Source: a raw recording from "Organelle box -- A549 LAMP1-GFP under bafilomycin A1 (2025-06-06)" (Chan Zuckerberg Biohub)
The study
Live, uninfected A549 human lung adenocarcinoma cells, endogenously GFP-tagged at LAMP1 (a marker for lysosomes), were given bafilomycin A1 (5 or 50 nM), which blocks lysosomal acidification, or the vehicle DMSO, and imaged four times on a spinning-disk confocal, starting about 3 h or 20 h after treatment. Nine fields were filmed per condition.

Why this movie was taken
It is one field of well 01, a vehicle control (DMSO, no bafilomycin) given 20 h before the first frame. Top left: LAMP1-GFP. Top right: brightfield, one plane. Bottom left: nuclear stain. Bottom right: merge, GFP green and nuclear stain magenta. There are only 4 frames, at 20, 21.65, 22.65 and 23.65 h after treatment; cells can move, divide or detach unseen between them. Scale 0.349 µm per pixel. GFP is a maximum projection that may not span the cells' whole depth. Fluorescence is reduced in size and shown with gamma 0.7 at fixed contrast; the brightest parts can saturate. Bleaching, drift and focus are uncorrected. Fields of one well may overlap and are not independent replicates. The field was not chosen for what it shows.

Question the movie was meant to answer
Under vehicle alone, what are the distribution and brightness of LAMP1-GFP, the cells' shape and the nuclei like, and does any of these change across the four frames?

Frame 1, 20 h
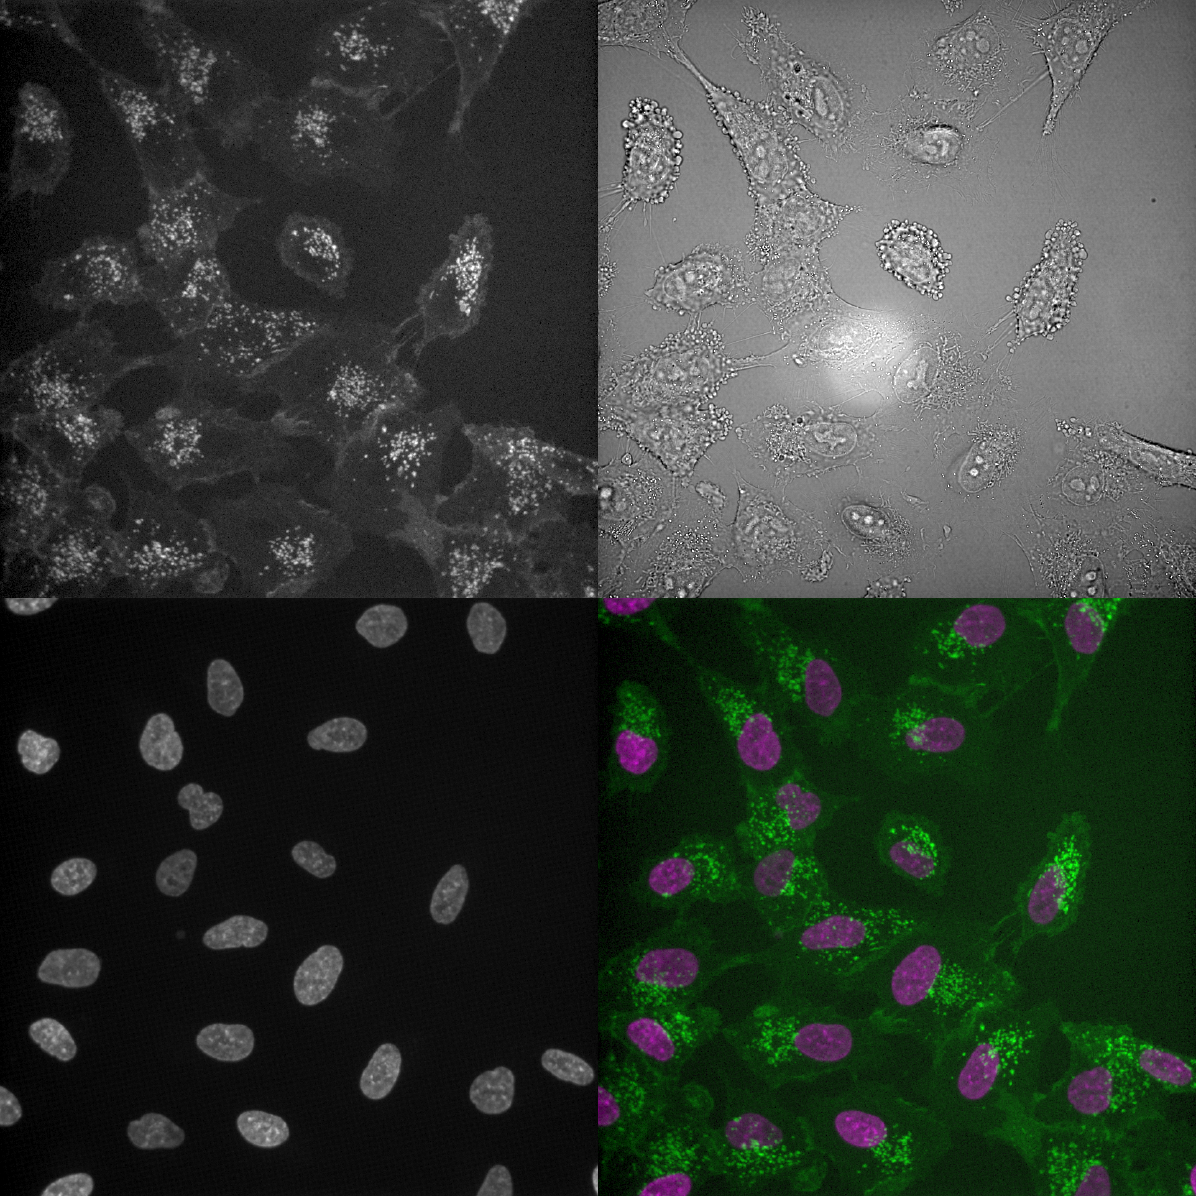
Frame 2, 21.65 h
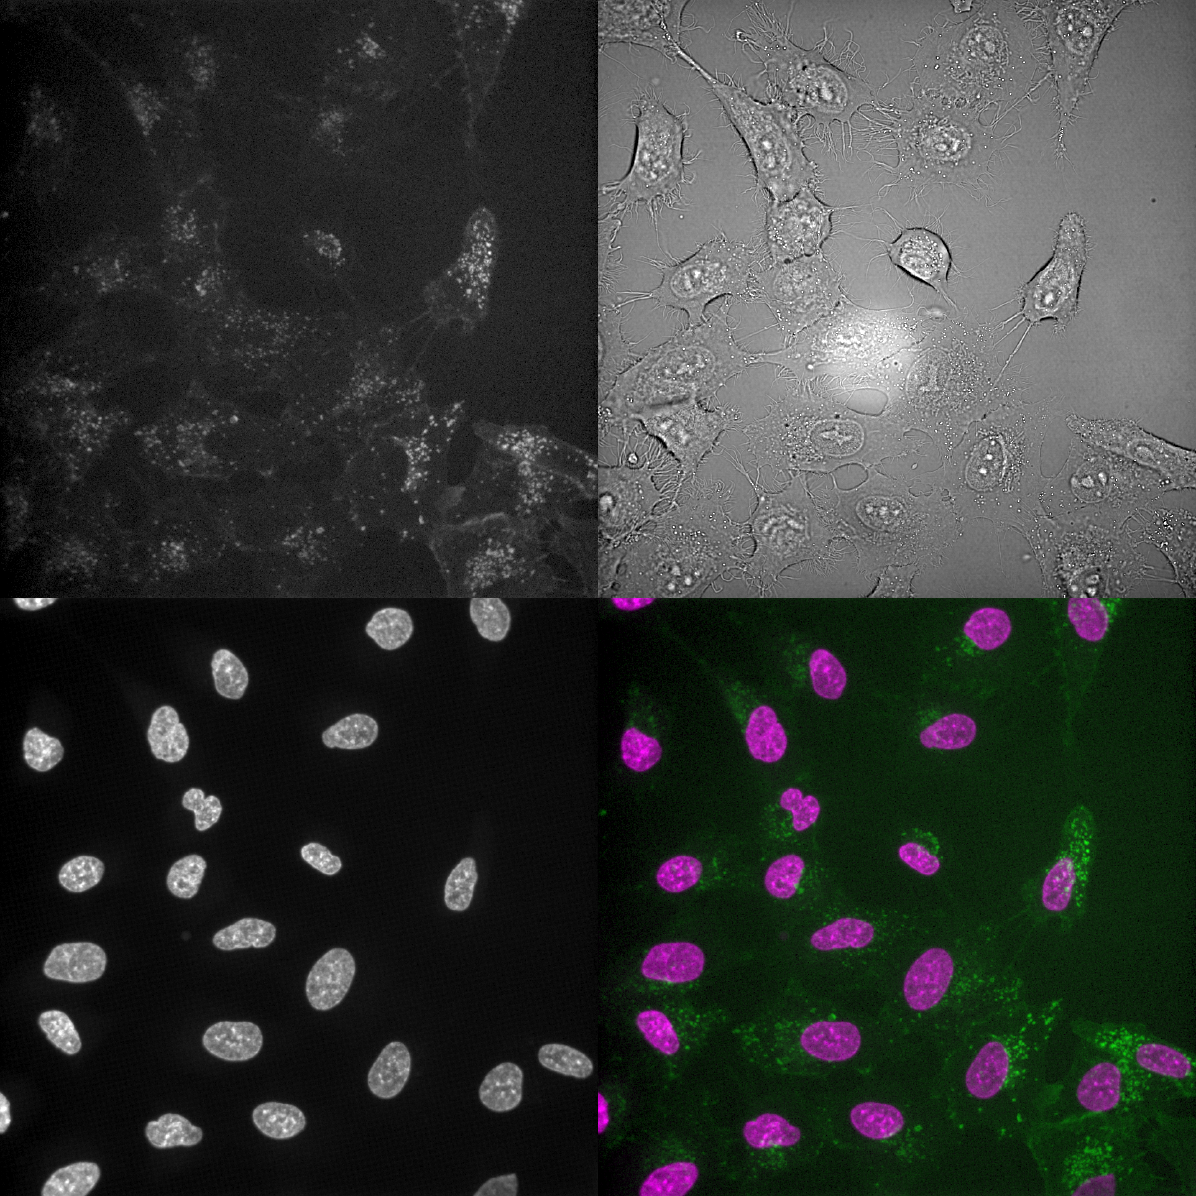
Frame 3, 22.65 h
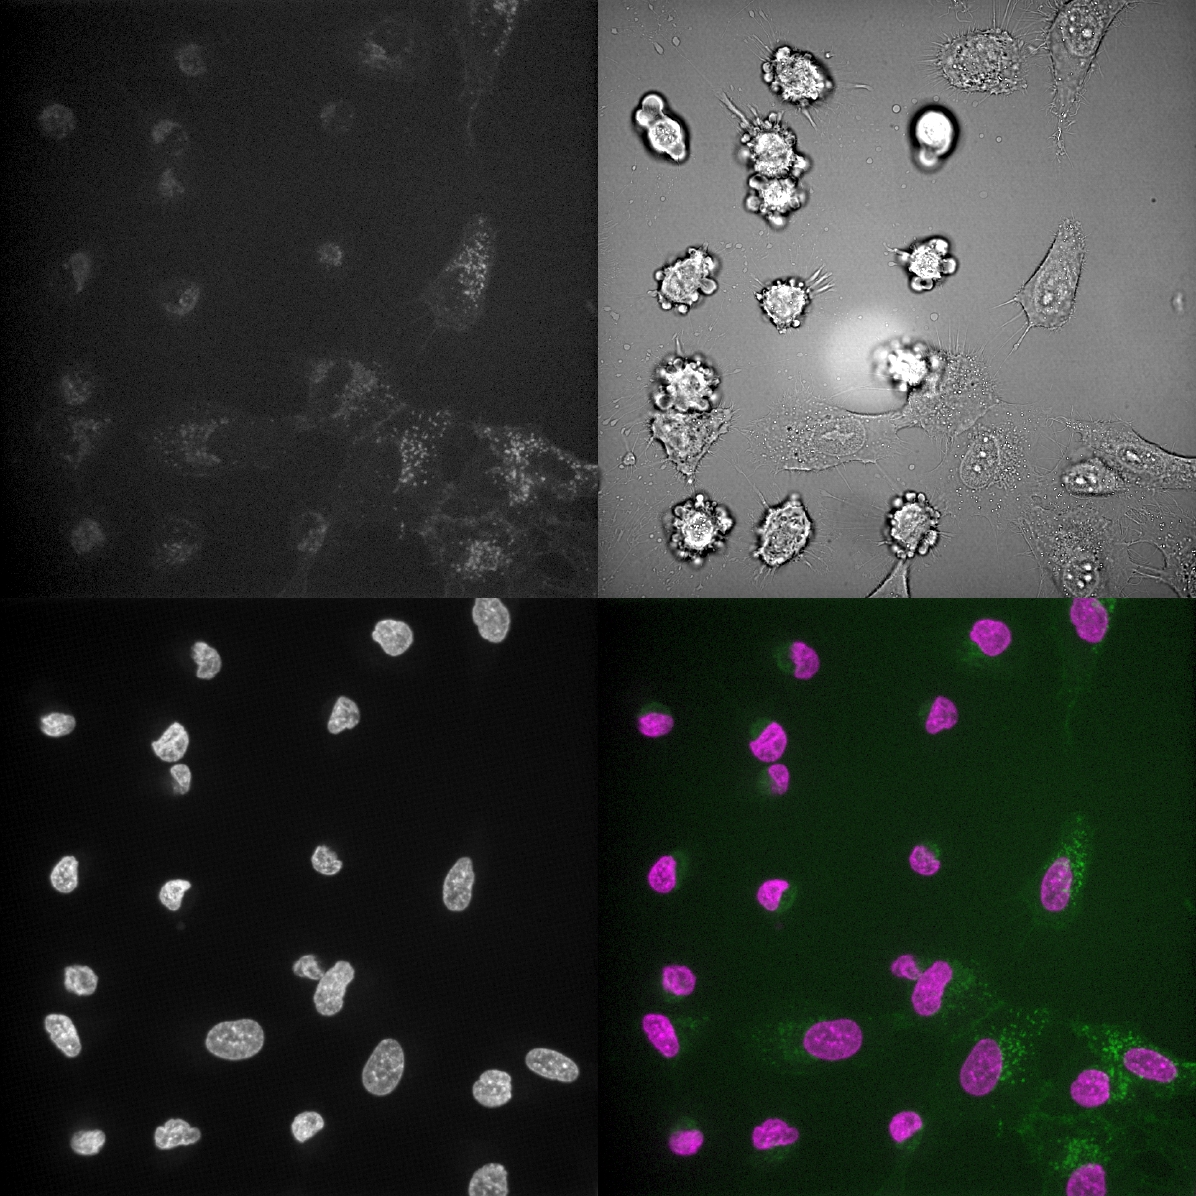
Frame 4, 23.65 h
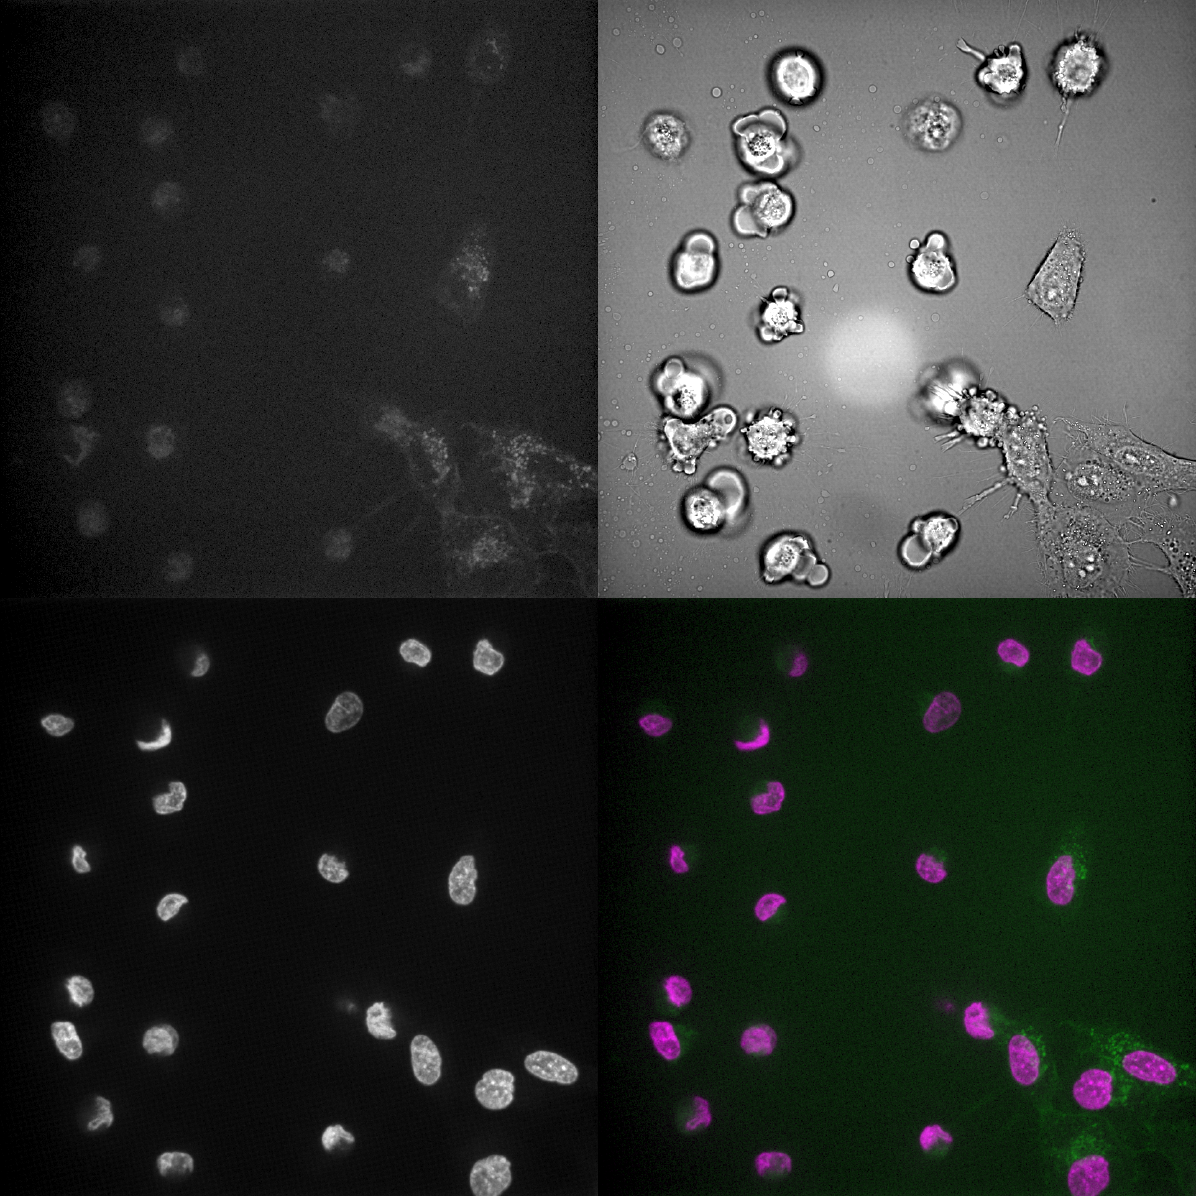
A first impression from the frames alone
Vehicle-control cells collapse in a near-synchronous, spatially biased wave after looking spread and calm. Seen: nearly all cells are spread at 21.65 h; 13 of 23 are refractile, mostly blebbing balls one hour later, and 18 of 23 at 23.65 h. By the notes' counts, 8 of 9 cells in the part also imaged from a neighbouring field had rounded by 22.65 h, against 5 of 14 elsewhere, and cells with the larger earlier LAMP1-GFP loss tended to go first. Known: excited fluorophores produce reactive oxygen species. Inference: accumulated light damage crosses a threshold, so these late frames are a poor baseline for bafilomycin. Density, medium or temperature problems, or DMSO itself, are not excluded. The top-right cells, which had bleached less, also rounded, so the match to light is imperfect.

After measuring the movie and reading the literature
Control cells collapse in patches; light suspected
In the vehicle-only control, 13 of 22 followed cells round up and bleb within one hour, in patches and often after losing more of their fluorescent tag; light damage from imaging is the leading explanation but was not tested directly.

The cells do collapse. They are spread at 20 and 21.65 h; one hour later 13 of 22 linked cells are rounded, most of them blebbing, and by 23.65 h 15 of 20. Nuclei shrink in step. The brightfield is one plane and the GFP a projection; neither could turn a flat cell into a blebbing ball, and survivors stay sharp in the same frames. Projection, fixed contrast, uneven illumination and rounding can, however, distort the GFP ratios. The cells were not calm at the start: many had a bleb fringe at 20 h, gone by 21.65 h, which did not predict collapse.

The cause is untested. No unlit area, dose series or stage positions are available. Two tests that could be run came out against a specific light map. First, in the zone shared with field 001000, 8 of 9 cells had rounded by 22.65 h against 9 of 25 elsewhere. Yet 24% of same-sized rectangles placed elsewhere on the joint mosaic do as well or better: the bias is real, but not specific to the overlap. Second, GFP lost before rounding, a rough record of light, separates the main movie's cells well (0.52 against 0.82 kept, AUC 0.95), also after position is removed (partial r -0.58, p 0.002). In 001000 its apparent success (AUC 0.82) vanishes after that correction, and in 000002 and 002002 it fails. Position alone does as well in 001000 and 000002. Across six movies the trend with bleaching is not significant (rho -0.64, p 0.17).

Collapse repeats in two more fields of the same well, one sharing cells with this one. The less-bleached fourth field mostly survives, losing cells mainly at its top edge (6 of 24 scored). Fields from a 3 h DMSO well and a 20 h bafilomycin well show almost none (0/27, 2/40), but differ in drug, time or density. One 20 h vehicle well cannot separate light from a weak well.

Light damage, perhaps in a sensitive well, remains the best single account, about 60%; local or well-wide stress about 25%. Reactive oxygen, wavelength, dye and actual death were not measured.

Light-induced rounding and death are already known; the nearest paper opened, PhotoFiTT, controls dose and itself warns that temperature or medium can mimic it. Neither the record nor a paper reports the effect here. What remains is practical: frames 3-4 of this well's collapsing fields are a poor baseline for bafilomycin.

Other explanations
1. Local or well-wide stress in well 01 (medium, temperature, sparse culture, long DMSO) without light as main cause: about 25%. For: only well 01 collapses; it is sparser than well 03; position predicts as well as GFP loss in two fields; bleb-fringed cells at frame 1. Against: same-well 002002 largely survives (6/24 scored) and collapse is patchy. Wells 03 and 04 survive but differ in density, time or drug, so they do not separate light from well.
2. Spread of damage from cell to cell or through medium: about 10%. For: clustered, progressive. Against: some isolated cells collapse; GFP loss comes first in the main movie.
3. GFP loss as an early sign of dying, not a dose record: about 5% as the whole account, and it would weaken the dosimeter argument. Not excluded now that the footprint match is not specific.
4. Well sensitisation together with light is counted in the best explanation. Nuclear stain rose 1.6-1.7 fold between frames 1 and 2 in the collapsing fields, 1.11 in 002002, 1.42 in well 04, 1.01 in well 03; uptake and focus are uncontrolled.
5. Focus, drift or display artefact: excluded as the source of the shape change.
6. Mitotic rounding: very unlikely; many simultaneous blebbing cells, no daughters seen.

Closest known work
Nearest: PMC12738901 (PhotoFiTT, passages opened): dose- and wavelength-dependent light damage in adherent CHO and HeLa cells, near-UV harmful from 0.6 J/cm2, stress rounding separated from mitotic rounding, more dead cells at high dose. It also warns that such patterns can come from temperature or media and need a control. Same: rounding and death as light damage. Differs: dose was controlled; here it was not. Left as new: only that this particular control well collapses.
PMC8718804 (passages opened): blue light on PC3-GFP cells; proposes an inflection point leading to immediate or delayed death. Differs: motility readout; intensity rather than total dose mattered.
PMC11567556 (passages opened): light dose in enteroids moves cells toward apoptosis; names blebbing as a usual sign. Differs: organoids, RNA-seq.
PMC11468280 (passages opened): Hoechst live imaging; cannot exclude phototoxicity above 4x. Differs: no collapse reported.
Searches on overlapping fields and light damage found no direct match in titles and abstracts.

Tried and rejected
Nine-field exposure map: only the main/001000 offset registered reliably; other pairs gave inconsistent or thin-strip offsets. Frame-1 blebbing as predictor: not significant. Specific match to the known overlap: 24% of shifted rectangles equal or exceed it. GFP loss as a general dosimeter: after position is removed it holds in 1 of 4 fields. Per-pass bleaching from the overlap: confounded by uneven illumination and later rounding. Frame-4 brightfield SD alone: misses rounded out-of-focus cells (for example main cells 3 and 4), so nuclear shrinkage was added.

